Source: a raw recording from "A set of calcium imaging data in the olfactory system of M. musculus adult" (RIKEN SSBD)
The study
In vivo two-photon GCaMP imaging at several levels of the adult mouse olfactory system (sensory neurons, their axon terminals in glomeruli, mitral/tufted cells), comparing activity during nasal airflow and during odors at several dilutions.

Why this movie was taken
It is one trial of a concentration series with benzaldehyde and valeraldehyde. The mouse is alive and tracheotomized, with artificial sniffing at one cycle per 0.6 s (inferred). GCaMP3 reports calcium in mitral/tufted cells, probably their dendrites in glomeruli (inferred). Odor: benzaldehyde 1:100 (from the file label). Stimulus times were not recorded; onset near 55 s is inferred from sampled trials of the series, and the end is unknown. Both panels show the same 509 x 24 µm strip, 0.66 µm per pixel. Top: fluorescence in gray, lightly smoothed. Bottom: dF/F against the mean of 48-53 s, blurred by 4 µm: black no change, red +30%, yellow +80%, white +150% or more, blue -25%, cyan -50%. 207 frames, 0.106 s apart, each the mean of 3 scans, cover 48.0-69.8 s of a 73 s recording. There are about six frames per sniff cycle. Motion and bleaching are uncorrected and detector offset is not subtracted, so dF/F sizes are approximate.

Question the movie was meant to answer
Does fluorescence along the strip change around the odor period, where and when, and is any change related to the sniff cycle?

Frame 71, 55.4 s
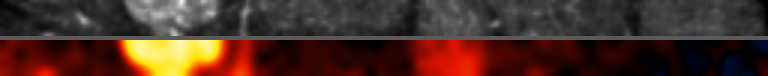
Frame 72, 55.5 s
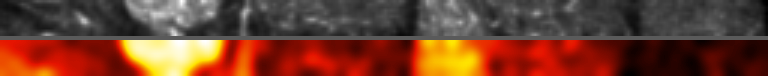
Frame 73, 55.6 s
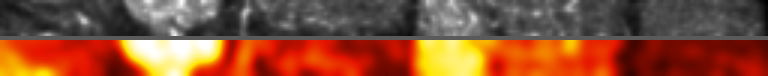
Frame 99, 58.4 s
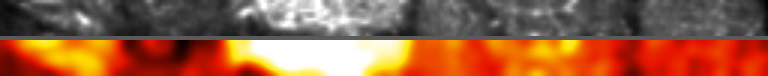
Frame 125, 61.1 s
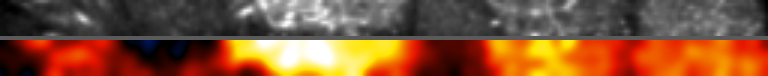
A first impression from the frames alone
Domains recruited first collapse, domains recruited later last. Seen: the first glomerulus (from about 55.2 s), the second (by 55.4-55.5 s) and the extreme corner of the first end (bright at 55.5-55.6 s) have all lost most of their signal by about 59 s. The persistent glomerulus (strong only by 56.0 s), third domain and far end (building to about 57.4 s) stay high to about 61 s. Inference: early, high-affinity inputs may saturate and adapt or enter depolarization block, while weaker inputs are sustained. Early winners could also recruit inhibition onto themselves. With six or so domains and one trial, the ordering could be chance.

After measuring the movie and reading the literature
Fastest-responding odor spots burn out first
When one mouse smelled strong benzaldehyde, the patches of smell-processing tissue that lit up first faded within about 3 seconds while later ones kept going, and the patches that faded did so more slowly when the odor was weaker.

The cause could not be tested here: no movie records sensory input or inhibition, each condition is a single trial in one mouse, and concentration may follow trial order. The ordering itself is clear in 3 of 5 movies, weak in one, and reversed in unselected blocks of the weakest.

At benzaldehyde 1:100, three domains respond first, between 55.22 and 55.37 s, and all three are near baseline by 60 s. The four later ones keep at least half their peak, and three fall together near 61.8 s, when the odor probably ends. Latency and persistence rank perfectly for seven hand-chosen domains, and still at rho 0.87 over 32 unselected blocks, with 0 of 31 circular shifts as high.

Drift, bleaching, saturated pixels and repeated frames do not explain it. Averaging three scans limits timing to 0.106 s, so small latency differences are uncertain, but it cannot make a several-second collapse. The strip is a 24 µm excerpt of the bulb, so neighbours outside it are unseen. The movie stops at 69.8 of 73 s, cutting off recovery.

The reader asked whether a glomerulus moves towards collapse as concentration rises. In 5 of 5 comparable glomerulus-odor pairs that collapse at 1:100, decay is slower when the odor is weaker. The clearest is the second glomerulus, which keeps 0.13 of its peak 4 s after onset at benzaldehyde 1:100 but 0.81 at 1:300 and 0.90 at 1:900. Against this, the middle glomerulus fades more at low benzaldehyde. In valeraldehyde 1:100 it starts as early and grows about as large as the second glomerulus, yet persists. Early onset therefore marks collapse in benzaldehyde but does not by itself cause or predict it.

My reading, inferred, is that strong effective drive gives both early onset and later silencing of that same glomerulus, with properties of each glomerulus also mattering. Sensory-neuron adaptation or block is favoured (about 0.4), then self-inhibition. Inhibition from neighbours in the strip fits poorly, since the first glomerulus collapses at benzaldehyde 1:900 when they are weak.

Silence sometimes outlasts the odor, but a restart was clear in only 1 of 8 near-complete collapses, and a larger after-response at weaker dose in only 1 glomerulus-odor pair, with the middle glomerulus opposing it. I treat this as a lead.

The nearest paper opened, PMC8059884, already reports steady sniff-linked input turning highly adapting at higher concentration. What is left is the rank match between latency and persistence within one strip. The probable source, Iwata 2017, was unavailable and may show these traces. Repeated, order-randomized trials with sensory-terminal imaging would decide the site.

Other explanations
Self-inhibition inside each glomerulus: fits drive-dependence and locality; cannot be separated from sensory adaptation without input imaging. About 0.25.
Inhibition from late-recruited neighbours: G1 collapses at Bz 1:900 although G3, D and E are weak (peaks 0.90, 0.60, 0.18); argues against it as main cause, but glomeruli outside the strip are unseen. About 0.1.
Mitral/tufted depolarization block: fits the plateau, but calcium would be expected to stay high, and it falls to baseline (expectation, inference). About 0.1.
Fixed glomerulus property regardless of concentration: against it, 5 of 5 pairs change decay with dilution; G1's benzaldehyde change is speed only, and glomerulus-specific differences (G3) plainly contribute.
Trial history or fatigue: file numbers run from strong to weak; if that is acquisition order, it is confounded with concentration. Not testable here.
Chance: rho 1.0 at n=7 is 1/5040 by shuffling, but the claim was picked from this trial.
Indicator or detector saturation could flatten sniff modulation, not cause a return to baseline.

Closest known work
Nearest opened: PMC8059884 (passages read; eNeuro 2021), glutamate imaging on mitral/tufted dendrites. Same: many glomerulus-odor pairs go from steady sniff-linked transients at low concentration to 'highly adapting' at higher, others are recruited over successive sniffs, and sniff coupling drops with concentration; attributed largely to input dynamics. Differs: glutamate, 10-fold range, 4 s odor. Left as new: the within-strip rank match of latency and persistence, not found in the passages read.
PMC6666444, Lecoq 2009 'Peripheral adaptation codes for high odor concentration in glomeruli' (tried, not in open collection): title and citing text suggest the same mechanism; not read.
PMC11908152 (passages read): more sensitive mitral/tufted glomeruli have more non-monotonic concentration responses; says this is not rapid adaptation and explains it by inhibition.
PMC8474650 (passages read): output adapts more than input over repeated pulses; supports a bulbar contribution, not collapse within one pulse.
PMC4672005 (not opened, abstract): adaptation and concentration alter mitral/tufted profiles similarly.

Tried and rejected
Latency as a sufficient predictor: fails for G3 in valeraldehyde 1:100 and reverses in blocks at 1:8100. Pooled correlation (rho 0.54, 27 domain-trials) is not relied on: it included threshold-level domains and non-independent trials. Peak or rise speed as a universal threshold: G3 in valeraldehyde 1:100 rises as fast as collapsing domains and persists. 'Stronger odor erases the after-response' as a general statement: dropped, 1 pair only and G3 opposes it. A restart in Bz 1:300 G1 (up to 0.21) is not localized to G1 in the map and is not counted. Detector offset does not alter fractions of peak.

